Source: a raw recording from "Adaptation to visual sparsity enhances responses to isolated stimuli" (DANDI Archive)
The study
The authors image genetically targeted neurons of the motion-vision pathways in the optic lobe of living, head-fixed Drosophila by two-photon microscopy while the fly views light and dark patterns. They ask whether and how these neurons adapt to stimulus sparsity, that is, whether contrast changes are rare and isolated or dense.

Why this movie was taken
It is one recording of many, covering several cell types of the ON (brightening) and OFF (darkening) pathways; it was not chosen for what it shows and may be uneventful. Mi1 neurons (ON-pathway medulla cells) express GCaMP6f (UAS-GC6f; R19F01; brighter = more calcium) in a 2-7-day-old female. One optic-lobe plane, 930 nm excitation. Top: fluorescence, background-subtracted, fixed contrast. Bottom: difference from each pixel's median in this clip (grey none, white brighter, black dimmer), more heavily smoothed. The clip is one minute, starting 8.1 min into a 15 min recording: 195 frames, each averaging 4 raw frames, about 0.31 s apart at the stated 13 frames/s (the file also carries a conflicting rate of 3). Stimulus identity and times, and spatial scale, are not recorded. No motion or bleaching correction was added to the authors' own motion correction; paired black and white edges may be tissue motion, speckle is photon noise, and faint stripes may be stray stimulus light.

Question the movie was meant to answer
Does calcium in Mi1 neurons change during visual stimulation, and if so where, when and in which direction?

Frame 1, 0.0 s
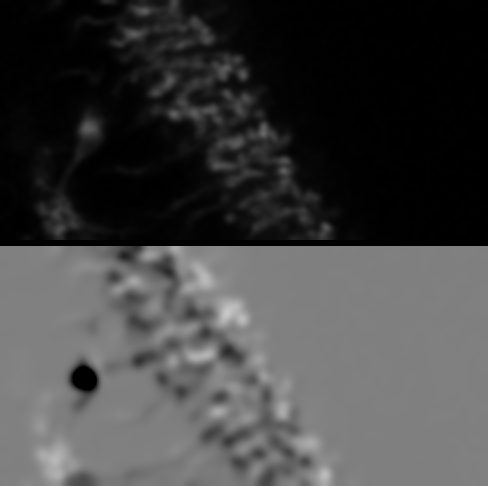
Mi1 neurons are columnar cells of the fly's medulla, one per visual column, so together they map the visual field. From other work, lamina L1 cells relay luminance changes to them through an inhibitory glutamate synapse, with GABAergic inhibition also shaping the ON response (PMC6845231). Brightening lowers L1's glutamate release, Mi1 depolarises, and calcium enters its terminals, where it drives output to the direction-selective T4 cells. GCaMP6f reports that calcium, with slower kinetics than voltage. The experiment asks whether these responses adapt when contrast changes are sparse or dense.

Here the repeated, fine GCaMP6f-labelled arbors form an oblique band of neuropil, probably one medulla stratum cut across many columns, with thin neurites leaving one side. A single rounded cell body sends a process to a separate arbor patch; whether it is Mi1 or another cell in the driver line is unclear.

The band as a whole is dim, about a quarter below its clip median, although brighter and dimmer spots alternate within it. The cell body is about 70% below its own median while the separate patch is roughly double its own. Opposite extremes in two structures fit an unusual focal depth better than calcium, so part of the band's low reading may be optical too. With stimulus times unknown, none of this can yet be called a visual response.

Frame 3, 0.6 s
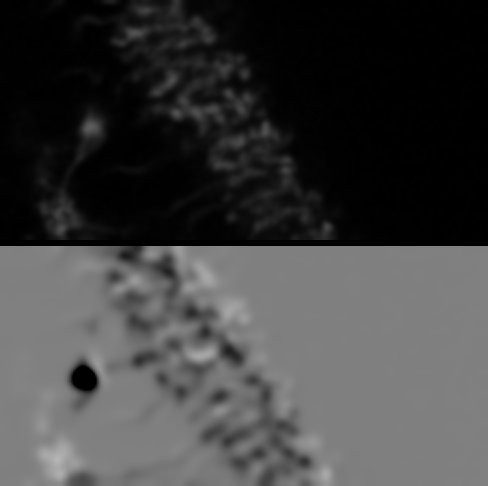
Calcium in the Mi1 arbors is probably falling, as though an earlier activation were wearing off. GCaMP6f fluorescence summed over the band drops by about 22% in 0.6 s, in every part of it and most at the end nearer the separate patch. The spots on the side away from the cell body, which began above their median, are now closer to it. The drop spans many columns and keeps the same fine pattern, so it suggests a decline shared across columns rather than one column switching off. Its pace fits calcium clearance plus the indicator's own decay. If Mi1 is following luminance, the drive from brightening may have ended or the scene may have darkened, but no stimulus record confirms this.

The separate arbor patch and the cell body keep their brightness to within a few per cent, which argues against weaker excitation, bleaching or a large focus change. All the tissue slides slightly toward the band's far edge, leaving a faint bright rim beside the cell body's dark spot. A sideways slide redistributes signal but should not remove it from the whole band, though a small focus change could explain part of the dimming.

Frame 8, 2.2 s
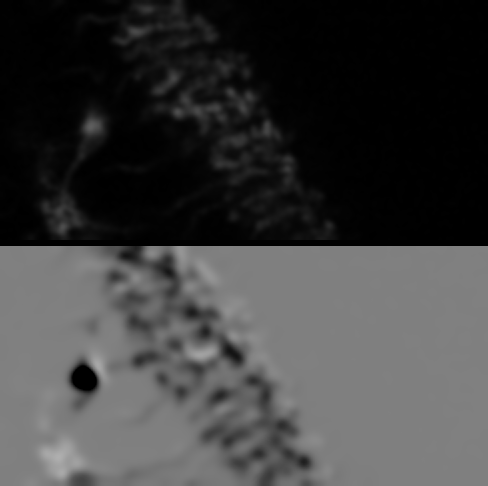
Calcium in the Mi1 arbors keeps falling, and no new activation appears. The band loses roughly another quarter of its GCaMP6f signal between 0.6 and 2.2 s, quickly at first and then ever more slowly, and again most at the end nearer the separate patch. That decelerating course, with a time constant near 1 s, is what calcium clearance and indicator decay would give after drive onto many columns has been withdrawn. It is too large and too shared to be a few spots switching off. A darker scene is the simplest cause for ON cells; adaptation to a steady scene is possible too, and neither can be tested without the stimulus record.

Tissue position strengthens this reading. The slide toward the far edge is over by about 1.2 s, yet the arbors go on dimming while the cell body and separate patch stay nearly level. A focal change would have to act on the band alone.

The cell body is bright beside its dark spot, so it is displaced, but it also remains far below its median when followed to its new position. Defocus, or low somatic calcium, must contribute to that. The steady light-dark mosaic within the band probably also reflects displacement and depth.

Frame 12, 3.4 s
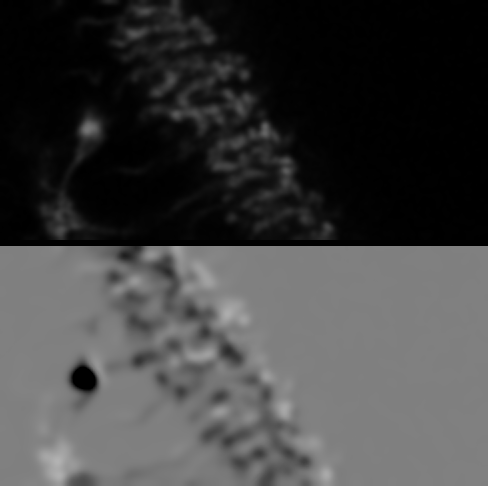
Calcium in the Mi1 arbors probably rises sharply again, ending the decline. The band sinks a little further to 2.8 s, about 58% below its clip median, its dimmest so far. GCaMP6f then climbs by about 60% in the 0.6 s to 3.4 s, in every part of the band at once and most steeply at the end nearer the separate patch. Most dark spots persist but become shallower, so many columns gain signal together. A rise this fast and broad fits renewed depolarisation, perhaps from brightening releasing Mi1 from L1's glutamatergic inhibition.

The separate patch barely changes, which argues against a field-wide change in excitation or detection. The tissue does slide back toward the cell-body side as the rise begins, and the cell body brightens by about a third from a very low level, so a focus change contributes. It need not explain everything: at 3.4 s the tissue is close to where it lay at 0.0 s, with the cell body and patch about as bright as then, and the band has returned most of the way to its starting level. The recovery also makes bleaching a poor explanation for the earlier fall.

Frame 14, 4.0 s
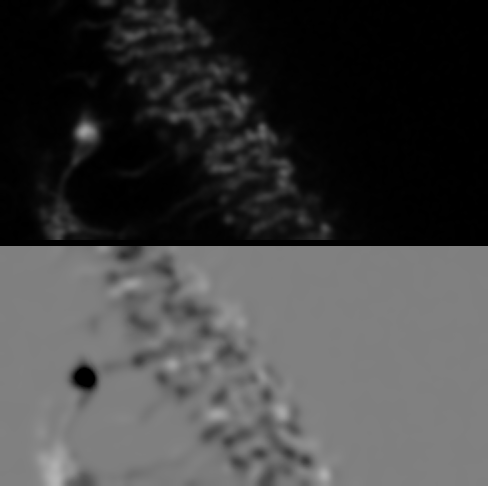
The Mi1 arbors finish their rise and then pause. GCaMP6f in the band gains a little more to 3.7 s and slips back by a few per cent at 4.0 s, ending only slightly above its 3.4 s level. What changes from here is mainly the imaged plane: the cell body and the arbor band slide together toward the cell-body side, probably from brain movement or a small movement of the fly. As they move, patches along the band's far edge fade and many dark spots become shallower, as expected if the arbors are returning toward their usual position.

The cell body brightens by more than a third while the separate patch dims. Opposite changes in the two structures mark a shift in depth as well as sideways, so from now on part of any gain in the band may be optical. This does not undo the 2.8–3.4 s rise, most of which came while the patch was steady, because a sideways slide alone cannot add that much signal to the whole band.

The cell body now sits almost on its dark spot yet remains about half its median, so defocus or genuinely lower somatic calcium must account for it. Modest Mi1 activity shared across columns is hidden by the movement.

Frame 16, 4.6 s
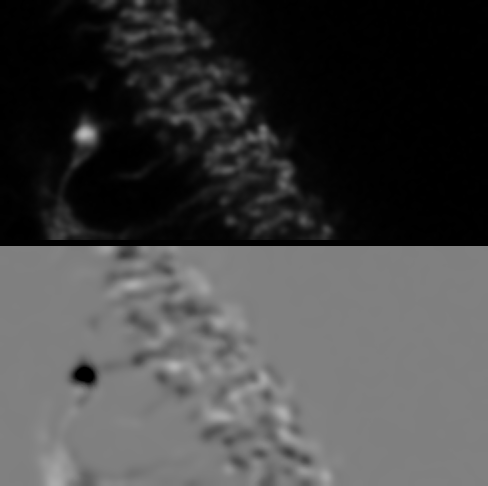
The Mi1 arbors brighten further, but the tissue is changing depth at the same time, so little of this can be assigned to calcium. GCaMP6f in the band rises steadily, by about 24% between 4.0 and 4.6 s, with roughly equal gains along its whole length. Dark spots become shallower across many columns, and patches brighten inside the band and along its far edge. A simple sideways slide should trade bright for dark, whereas here gains outnumber losses, so a shared depolarisation, perhaps as the scene brightens, remains plausible.

The cell body, however, brightens by the same fraction over the same frames while shifting toward its own process, and the separate patch dims by about a tenth. A thin neurite beside the band becomes clearer. These mixed changes argue against stronger excitation or detection everywhere and fit a focal plane moving into the cell body and band and out of the patch. The rise is also spread over several frames, rather than being the single quick step expected of a sharp luminance onset. Whether the gain persists after the tissue settles, then decays, would help separate the two.

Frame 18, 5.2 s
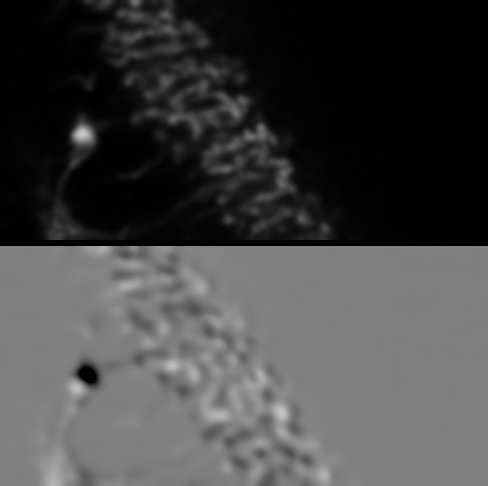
The Mi1 arbors reach a plateau while the tissue completes a change of depth. GCaMP6f in the band gains about another 9% from 4.6 to 4.9 s and then levels off near its clip median by 5.2 s. The cell body brightens with it to 4.9 s and the separate patch dims, as in the preceding frames, so focus probably supplies much of this last step. A real Mi1 calcium rise may lie underneath, because the arbors have gained more signal since their low than the early optical changes readily explain.

By 5.2 s the cell body and band have slid together away from the band's far edge. The arbors' bright and dark GCaMP6f spots rearrange into a finer mosaic, as expected when fixed branches cross a fixed reference. The cell body settles toward its process from 4.9 s, leaving a bright rim beside its dark spot. A faint neurite running from it toward the band also becomes clearer, probably because the focal plane has changed.

Because the tissue has not settled, a maintained Mi1 calcium rise remains possible but cannot be separated from refocusing.

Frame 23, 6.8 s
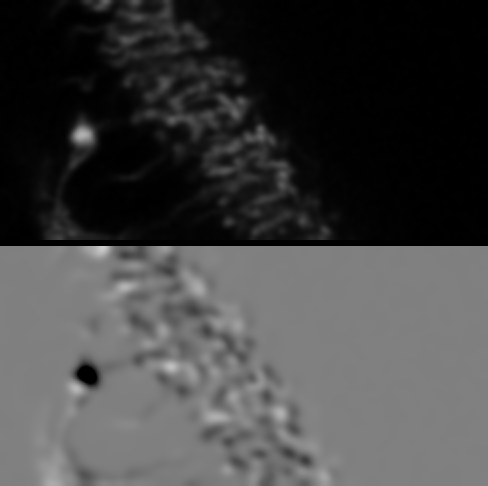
The Mi1 arbors probably lose calcium over this interval, after a spell of movement that changes their pattern more than their brightness. At 5.5–5.8 s individual GCaMP6f branches look brighter in the middle columns and along the far edge, but the band's total signal slips by a few per cent. The cell body dims and the separate patch brightens in the same frames, so the plane has moved away and branches have been rearranged. No calcium rise is needed.

The fall that follows is better supported. From 6.2 to 6.8 s the arbors lose about 14% of their signal, at similar rates along the whole band, while their fine pattern is preserved almost exactly. Over those same frames the cell body dims by only about 4% and the separate patch stays level. Neither a sideways slide nor weaker detection across the field would dim the band alone in this way, and a focus change would be expected to alter the pattern or the other two structures. The pace fits calcium clearing as excitatory drive wanes, perhaps after the scene darkens.

The loss is small beside the fall before 2.8 s, and a tilt confined to the band remains possible.

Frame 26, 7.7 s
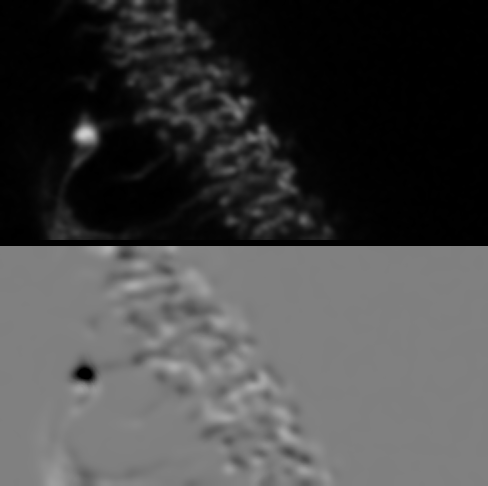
The Mi1 arbors end their decline, but the brightening that follows is probably due at least partly to brain movement rather than to renewed calcium entry alone. From 6.8 to 7.1 s the band gains only slightly, so the loss has stopped. By 7.4 s the cell body and arbors slide together toward the band's far edge, and they move slightly further by 7.7 s. Over those frames GCaMP6f-labelled branches brighten along the whole band, by about 10% in total, and many dark spots become shallower.

The cell body brightens by about a quarter at the same time, and its deficit and bright rim shrink, as expected if the tissue is returning toward its usual position or focus. The separate patch changes little, so stronger excitation everywhere is unlikely. A modest shared Mi1 depolarisation could add to the gain.

The recovery is therefore ambiguous, but the fall before it is not weakened: the cell body barely dimmed during that fall, whereas it changes markedly now. Movement of the kind that brightens the cell body cannot have produced the earlier loss on its own.

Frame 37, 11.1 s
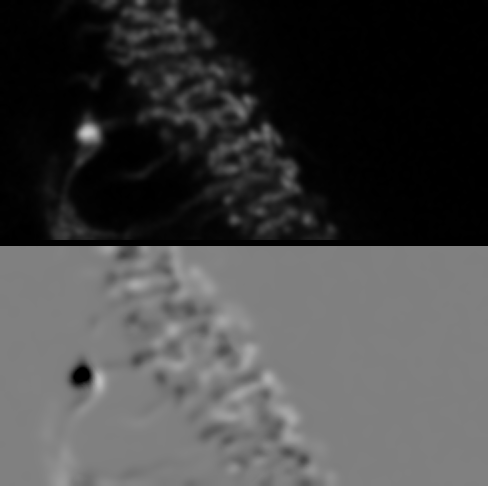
The Mi1 arbors show no sustained calcium response that can be separated from brain movement. At 8.3 s the tissue slips slightly toward the band's far edge and the band loses about 3% of its signal, regained by 8.9 s. The arbors then brighten modestly to a shallow peak at 9.8 s, about 4% above their 9.2 s level, with similar gains along their length. A focal step at 8.9 s, when the cell body dims and the separate patch brightens, precedes this. From 9.2 to 9.8 s both structures are steady, so a small shared depolarisation is possible.

The peak passes quickly: GCaMP6f slips back by about 7% to 11.1 s. From 10.5 to 11.1 s the cell body and band slide together toward the far edge. The cell body gains a bright rim on its band-facing side, the middle columns lose bright patches, and that edge gains them, a redistribution that fits moving branches. The separate patch does not change appreciably in either slip. The slow decline could be calcium easing back, but at this size it cannot be distinguished from position.

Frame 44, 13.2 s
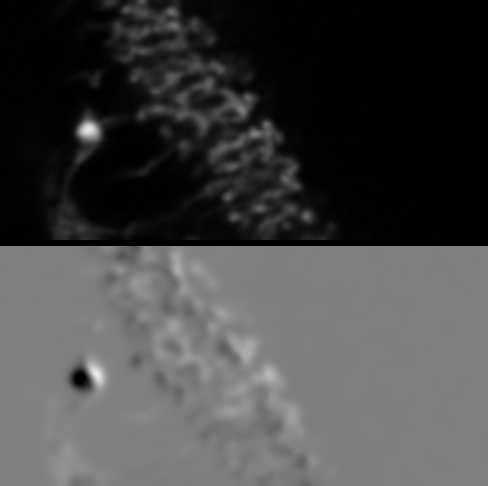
The Mi1 arbors show no distinct calcium response here. From 11.1 to 12.9 s GCaMP6f in the band stays within about 5% of one level, with the same fine mosaic, apart from a one-frame dip at 12.0 s. Meanwhile the separate patch slowly brightens and the cell body dims until 12.6 s, which marks a gradual drift in depth. The band hardly follows it, so a drift of this kind has little effect on the arbors' summed signal. The cell body's band-facing rim also brightens, weakens and brightens again as the tissue jitters.

The plane then changes abruptly. Between 12.6 and 13.2 s the cell body brightens by about a quarter, sliding away from its descending process at the end, and the separate patch dims. The neurite reaching from the cell body toward the band becomes clearer, and across the band both dark and bright spots soften. Fading in both directions fits branches moving closer to their usual position and focus. Losses fade more than gains, so a small shared calcium rise could add to this.

The cell body now shows a strong bright rim against a smaller deficit, so displacement and focus probably explain most of its low reading.

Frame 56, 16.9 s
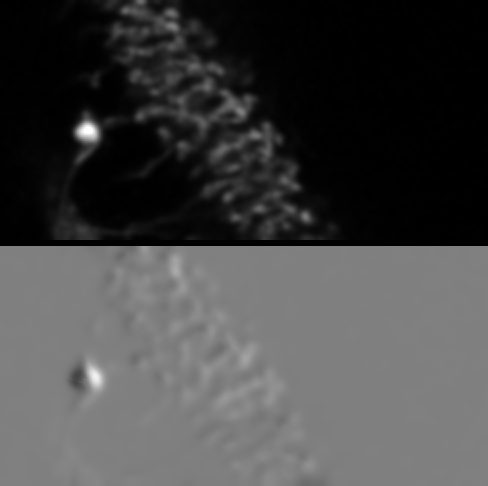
The Mi1 arbors show no convincing calcium response here; instead the brain moves back toward its usual position and focus. From 13.8 to 16.3 s the GCaMP6f pattern in the band holds almost steady, so these columns undergo no shared rise or fall large enough to stand out. The cell body's bright rim, stronger by 13.8 s, stays with its deficit.

By 16.9 s bright and dark spots fade together across most columns. The cell body brightens gradually over the interval to about its median, and its deficit shrinks sharply in the last frames as the tissue slides back. The separate patch falls from about half again its median to within a fifth of it, and a thin neurite leaving the band weakens, even as the cell body's link toward the band becomes clearer. Opposite changes in different structures fit a small focus or tilt change better than calcium entry or clearance.

The band peaks briefly at 16.6 s, about 6% above its median, and stays slightly above it at 16.9 s, so a weak Mi1 rise is possible. Because the cell body recovers with position and focus, displacement and defocus, rather than low somatic calcium, probably explain most of its earlier deficit.

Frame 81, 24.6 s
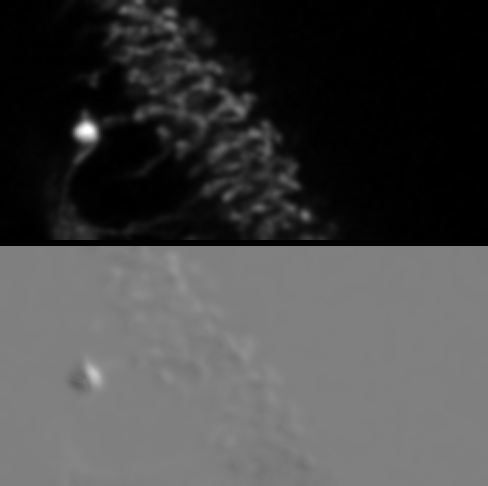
The Mi1 arbors may have had a brief regional drop in calcium, but they show no sustained response. From 16.9 to 19.4 s GCaMP6f fades in the half of the band nearer the separate patch, passing from slightly above its median to slightly below, while the other half stays near or just above its own. By 20.9 s the dimmed half has largely recovered and the other half brightens modestly. The cell body's rim shrinks during the fade, so movement contributes. However, the cell body looks much alike at 19.4 and 24.6 s, yet the dimmed half is darker at 19.4 s, so sideways displacement alone explains that dip poorly. Darkening in part of the visual field could do so by inhibiting a group of columns through L1, although local tilt remains possible.

The fine mosaic sharpens again at 22.2–23.4 s, then nearly vanishes by 24.6 s, probably as the tissue nears its usual position. The weak local rise I allowed at 16.9 s did not last.

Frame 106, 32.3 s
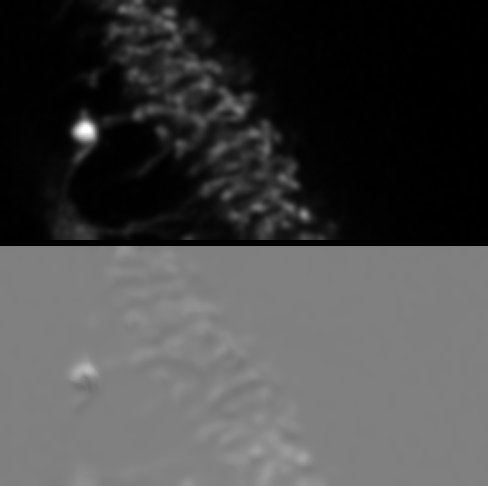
The Mi1 arbors probably pass through a small regional calcium dip, then gain calcium before the brain moves. From 24.6 to 28.3 s the band stays close to its median, with only a faint, shifting mosaic. By 29.8 s GCaMP6f falls along the far edge in the half nearer the separate patch, reaching about 10% below its level there at 30.5 s, and by 31.1 s the loss reaches the middle columns while the extreme end recovers. It is smooth rather than split into light-dark pairs, and the cell body is then near its own median, so sideways displacement explains it poorly. Weakened drive from part of the visual field could do this, as I suggested for 19.4 s, although local tilt remains possible.

Brightening starts at 31.7 s at the band's end nearer the separate patch, with the tissue at its usual position, and grows there to nearly 20% above median by 32.3 s. Only in that last frame does the cell body slide away from its descending process and paired light-dark stripes run through the band. The rise therefore precedes the slide, so renewed Mi1 depolarisation in those columns is the better explanation. The cell body keeps its brightness, and the separate patch's apparent gain largely follows the shift.

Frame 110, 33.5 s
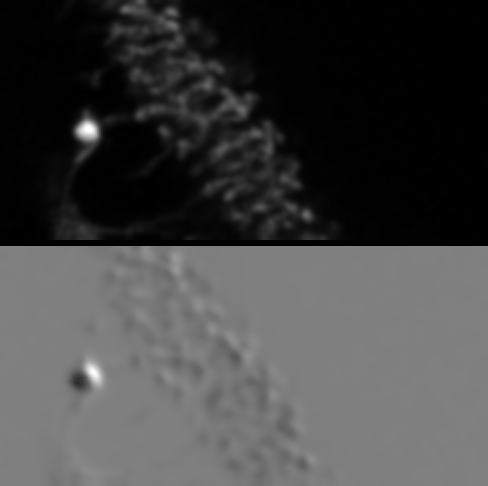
The Mi1 arbors probably lose calcium here, in one of the better-supported changes of the clip so far. At 32.6 s GCaMP6f is still raised along the band. By 32.9 s the tissue has slid back near its usual position and the stripes vanish, leaving the arbors only faintly above their median. At 33.2 s the cell body returns almost exactly to its 32.3–32.6 s position and stays similarly bright, yet the band has lost about 13% of its 32.6 s signal across many columns. Sideways displacement therefore cannot explain the fall. Its pace fits calcium clearance plus GCaMP6f decay as drive onto Mi1 wanes, perhaps because the scene darkens.

This strengthens the case that depolarisation contributed to the 32.3 s brightening. The separate patch, followed as the tissue moves, changes by only a few per cent, so neither dimming across the field nor a large focus change accounts for the loss.

By 33.5 s the cell body and band shift toward the far edge. Losses still dominate, reaching about 30% at the end nearer the separate patch against 13% at the opposite end. Their sum over the band keeps falling, so motion blurs the pattern but not the direction of change.

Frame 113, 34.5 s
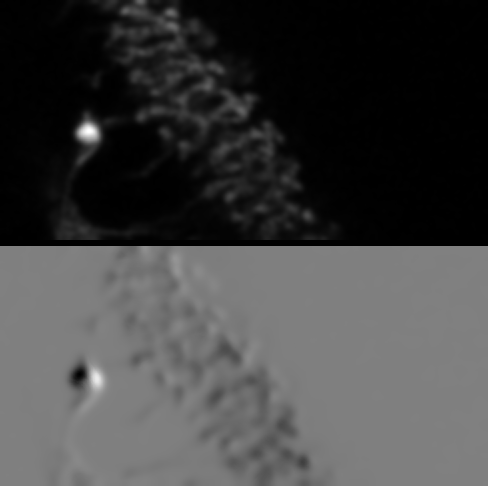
Calcium in the Mi1 arbors probably keeps falling, which extends the decline that began after 32.6 s. At 33.8 s the cell body's paired bright and dark rims shrink, so the tissue is closer to its usual position. Even so, the band's GCaMP6f gains disappear and a fairly smooth loss remains in the half nearer the separate patch. Sideways displacement should have faded along with the rims, so it explains this loss poorly. By 34.2–34.5 s the loss deepens there and spreads more weakly into the other half, leaving bright traces mainly at that half's far edge.

A fall continuing for over a second suggests that drive onto many columns is being withdrawn, perhaps because darkening raises L1's glutamatergic inhibition. The regional bias would fit part of the visual field darkening more or earlier.

The separate patch stays near its median, which argues against field-wide dimming but not local tilt. At 34.5 s the cell body slides again, so displacement probably exaggerates the deepest spots.

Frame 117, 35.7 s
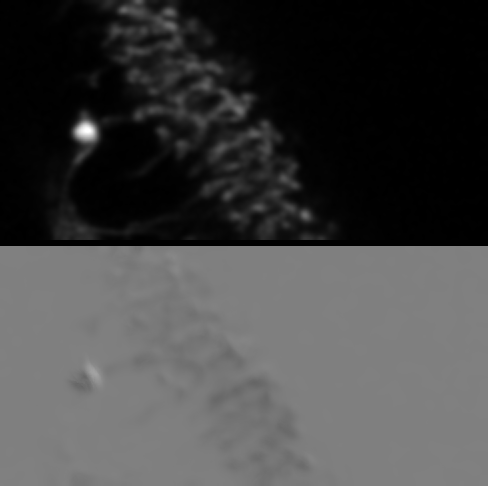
The Mi1 arbors probably stop losing calcium and then recover about half of what they lost, without activation above their median. From 34.5 to 34.8 s neither the cell body nor the band changes much, and the band reaches its low, about a third below its 32.6 s level, so the decline has levelled off. At 35.1 s the tissue slides back toward its usual position and the cell body's paired rims shrink sharply. GCaMP6f losses survive this move as a smoother deficit, deepest in the half nearer the separate patch. That supports a real regional calcium drop rather than a shift of branches.

By 35.7 s this deficit eases across all columns, but the band is still about 13% below its median, and more in the half nearer the separate patch. A recovery beginning this quickly could reflect easing of L1's inhibition as Mi1 voltage returns toward rest. The cell body's rims also keep fading, so a little of the gain may be tissue settling or refocusing, yet its brightness changes by only a few per cent. The separate patch stays near its median, which argues against field-wide brightening.

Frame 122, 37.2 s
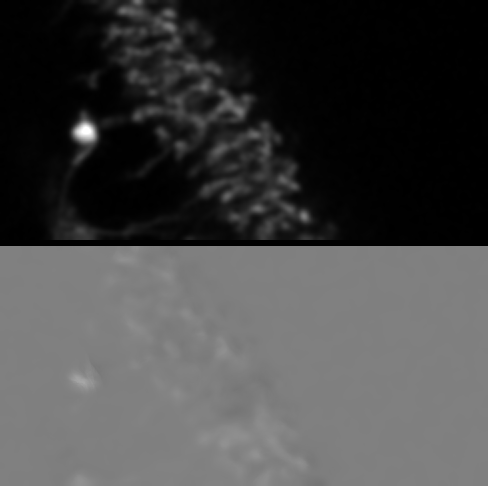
Calcium in the Mi1 arbors probably keeps recovering, and the columns at the end of the band nearer the separate patch rise above their median. At 36.0–36.3 s the cell body slides away from the band and light-dark stripes appear among the arbors. GCaMP6f reaches 7% below median at 36.0 s and then drops back a little at 36.3 s. By 36.6 s the stripes fade, leaving a fairly smooth deficit in columns of the half nearer the separate patch.

From 36.6 to 37.2 s every part of the band gains signal together. The end nearer the patch gains most, nearly a fifth, and so crosses above its median while the columns beside it, which started lowest, are only approaching theirs. The result looks like a bright region next to a shrinking dark one, but the parts rise at the same time, so it does not show brightening reaching neighbouring columns in turn. Relief of L1's inhibition across the field, with stronger drive to those end columns, would fit.

The cell body moves little after 36.6 s and the separate patch does not brighten, so displacement, stronger excitation and a general focus change explain the rise poorly. A local tilt cannot be excluded.

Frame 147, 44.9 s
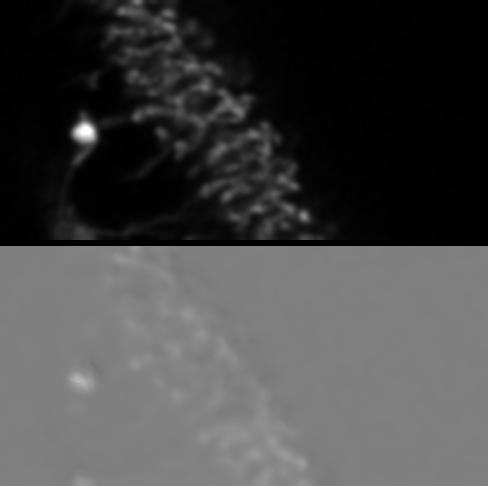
Calcium in the Mi1 arbors stays slightly raised, interrupted by a brief dip. At 37.2–38.5 s the end of the band nearer the separate patch builds its gain to about 15% above median, while neighbouring columns stay slightly low. At 39.7 s the brain slides and stripes cross the arbors. With the stripes gone, GCaMP6f falls between 40.6 and 41.2 s by about 10% over the band and 16% at the end nearer the patch. The loss is smooth and reaches every column, deepest along that half's far edge. The cell body sits close to its 37.2 s position and stays bright, so sideways displacement explains it poorly.

Much of the loss is regained within a single frame, by 41.5 s, and small wavering follows to 42.5 s. So short an event could be a brief pause in drive, with L1's inhibition strengthening and easing again, or a momentary depth jitter. It is far smaller and shorter than the fall that began at 32.6 s, and too slight to suggest a repeat of it.

After another slide at 43.7 s, the arbors at 44.9 s are mildly above their median nearly everywhere, including the formerly low columns. The cell body's persistent brightness leaves a lasting focus shift possible.

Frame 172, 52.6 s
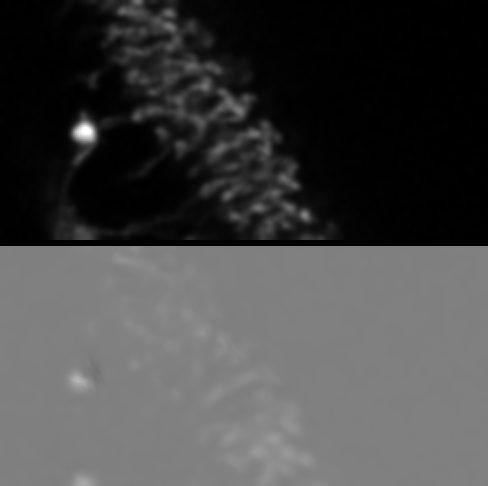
The Mi1 arbors fluctuate slightly but show no large calcium response here. GCaMP6f dips for about one frame at 46.5 s, by roughly 7% over the band and 10% at the end nearer the separate patch, and again slightly at 47.7 s, recovering each time within a frame or two. The cell body barely moves in either dip, though a jerk follows the first. These resemble the brief dip at 41.2 s and come at irregular intervals, so they could be short pauses in drive or depth jitter.

A slightly longer gain follows. From 48.6 to 49.5 s that same end climbs to about 25% above its median and the whole band to 9%, then both fall back by 49.8–50.2 s. The cell body holds still and its brightness is unchanged, so a small Mi1 depolarisation in those columns is plausible, though weak.

From 50.5 s the tissue shifts, and at 51.4 s the cell body's bright rim is on the band-facing side and whole branches stand out as bright outlines, including the neurite to the band. This is brain movement, largely reversed by 52.6 s, when a mild gain remains mostly in the half nearer the separate patch. The separate patch seems brighter then, mainly because it has moved.

